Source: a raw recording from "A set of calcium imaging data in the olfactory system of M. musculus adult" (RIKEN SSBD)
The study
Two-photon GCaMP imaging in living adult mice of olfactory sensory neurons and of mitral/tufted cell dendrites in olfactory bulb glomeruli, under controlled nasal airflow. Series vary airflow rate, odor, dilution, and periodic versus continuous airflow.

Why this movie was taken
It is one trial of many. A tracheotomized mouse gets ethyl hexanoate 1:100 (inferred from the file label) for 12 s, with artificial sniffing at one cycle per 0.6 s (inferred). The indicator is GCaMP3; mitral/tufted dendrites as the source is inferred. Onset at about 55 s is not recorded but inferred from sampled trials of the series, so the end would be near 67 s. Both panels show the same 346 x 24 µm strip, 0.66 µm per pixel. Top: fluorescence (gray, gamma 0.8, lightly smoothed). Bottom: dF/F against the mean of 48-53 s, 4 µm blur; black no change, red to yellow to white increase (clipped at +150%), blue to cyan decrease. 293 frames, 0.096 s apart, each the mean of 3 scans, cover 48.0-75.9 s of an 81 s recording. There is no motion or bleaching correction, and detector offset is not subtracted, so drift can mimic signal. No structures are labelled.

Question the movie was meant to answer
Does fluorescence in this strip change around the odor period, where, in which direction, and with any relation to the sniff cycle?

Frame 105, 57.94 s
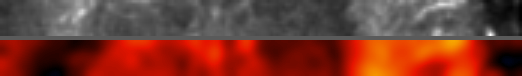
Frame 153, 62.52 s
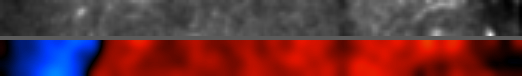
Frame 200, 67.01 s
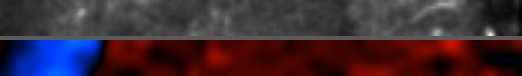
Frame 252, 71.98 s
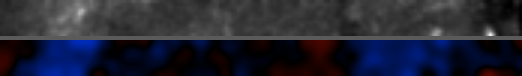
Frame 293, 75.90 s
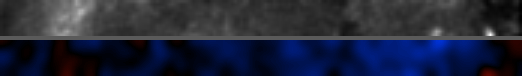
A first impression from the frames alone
Two separated territories leave their post-odor states at nearly the same time, about 4 s after the main odor response ends. Seen: the quiet zone pulses after odor and weakens by about 70.7 s. The streaked tufts stay suppressed until about 70.9 s and then resume cycling. The middle and mottled tufts have already stopped responding. Inference: a shared slow cause, such as residual odor clearing from nose or tubing, could maintain suppression in one glomerulus and drive another; alternatively, suppression and pulsing could belong to one inhibitory circuit. The notes treat these two events separately. The match could be chance in one trial, and weak quiet-zone patches near 71.89-71.98 s make its end uncertain.

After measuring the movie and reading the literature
Silenced bulb patch restarts out of step
In 3 of 3 trials one patch of the mouse olfactory bulb stays subdued for about 4 s after a smell ends and then pulses again nearly out of step with its earlier rhythm; a second patch's after-response usually, but not always, fades before that.

The strip holds territories that follow artificial sniffing at about 1.67 Hz in clean air. Ethyl hexanoate first excites all of them. The streaked left territory then loses most of its rhythm and falls below baseline, while the mottled right one pulses with each sniff until odor ends.

What speaks against the note comes first. Its two states end together in one of three trials. By last half-crossing the quiet zone ends 3.63, 2.19 and 2.67 s after odor; the streaked territory begins its main recovery at 3.73, 3.91 and 3.72 s. The given trial thus supports the reader on this measure, the two replicates do not. In the given trial the quiet-zone end is also poorly defined (95% 2.0-4.9 s).

The two lingering states themselves are real in 3 of 3 trials: the quiet zone stays raised and pulsing, and the streaked territory nearly without rhythm, after the other two have stopped. In trial 20 the streaked level is close to baseline, so 'suppressed' there applies to the rhythm. Release of the streaked territory also begins at once when odor ends, then stalls.

The shared slow cause therefore loses its main support but is not excluded: one clearing odor with two thresholds could do this, and no odor measurement exists. A circuit in which the quiet zone holds the streaked territory down fits poorly, because in trial 16 the streaked signal dips as the quiet zone stops, and their correlation is positive in two trials and negative in one.

A further result was not in the note. In 3 of 3 trials the streaked rhythm regrows 0.40-0.45 cycle from its pre-odor phase and relaxes to 0.28-0.36 by the end, while the other three territories stay within 0.05 cycle. A weak rhythm with much the same shift, 0.42-0.48 cycle, is already present during odor. So this is an odor-period shift that outlasts odor. Near antiphase, advance and delay cannot be separated, and loss of one of two components was not tested.

Processing: each frame averages three scans and the movie is blurred and gamma-coded, but all regions share this. An injected rhythm of unchanged phase is recovered within 0.07 cycle. The excerpt ends at 75.9 s, before phase has fully returned.

Persistent post-odor states (PMC13066794) and odor-evoked phase shifts (PMC7378796) are known. What may be new is the slow return of phase after odor in one territory, one field, probably one mouse. Cause is untested. The probable source, Iwata 2017, was not read.

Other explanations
(1) Residual odor clearing, read at two thresholds (about 35%, can overlap with the best reading). For: S phase stays shifted after odor and relaxes back, as lingering odor might cause. Against: T and M stop within about 1 s; variable Q end with constant S start needs variation in one readout only. Not testable here.
(2) One inhibitory circuit, Q holding S down (about 10%). For: Q ends before or with S recovery in 3 of 3. Against: in trial 16 S falls (-0.25 to -0.34) as Q ends; correlation sign differs between trials.
(3) True simultaneous exit (about 7%). For: trial 17. Against: trials 16 and 20.
(4) Motion, bleaching, bleed-through or processing (about 5%). Against: no duplicated frames, saturation about 0.05%; mean post-odor shift 0.21 px or less, though excursions reach 2.3 px; phase shift 0.28-0.46 cycle throughout S and mostly gone by x 105 (0.02-0.16); an injected rhythm of unchanged phase on the real slow S trend comes back within 0.07 cycle in 300 runs per trial. Slow baseline decline may lower late Q and T.
(5) Two S components with different phases, one lost after odor, rather than a moving phase: not tested.

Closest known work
Nearest: PMC13066794 (passages opened): mouse mitral/tufted glomeruli show post-odor responses anticorrelated with odor responses that persist long after offset; odor timing checked by photoionization detector. Same: territory-specific states outlasting odor. Left as new: paired exit times, and sniff phase after odor (not in passages read).
PMC7378796 (passages opened): sniff-locking and odor-evoked phase shift in putative mitral cells. Same: odor shifts sniff phase. Left: its slow return after odor (not in passages read).
PMC8059884 (passages opened): diverse glutamate input dynamics, some returning slowly after offset; calcium suppression nearly always mirrored in input. PMC3610170 (passages opened): apparent offset responses from sniff bursts; unlikely under artificial sniffing. PMC6597857 (passages opened): inhalation-linked suppression. PMC13116878 (passages opened): clean-air glomerular activity, citing Iwata. PMC7335155 (passages opened): antagonism in receptor neurons. PMC6397952 (abstract only): responses to concentration decrease.

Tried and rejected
Shared exit time as a rule: fails in 2 of 3 trials, holds in trial 17. My own first reading of a fixed two-second gap: rejected, since it compared half-levels and trial 17 shrinks to 0.1 s by last crossing. My first reading of the phase shift as arising after odor: rejected, it is present during odor. Q as silent outside odor: rejected. Frequency error as cause: absolute shift moves with assumed frequency, but M, Q and T on the same clock do not shift. Detrending as cause: rejected by injection and by a fit without that filter, 0.45, 0.40, 0.46 cycle. Motion: right-edge spot does not show more sniff-locked movement after odor beyond 0.077 to 0.086 px in trial 17, and less in 16 and 20. First motion script failed, rerun in a check.

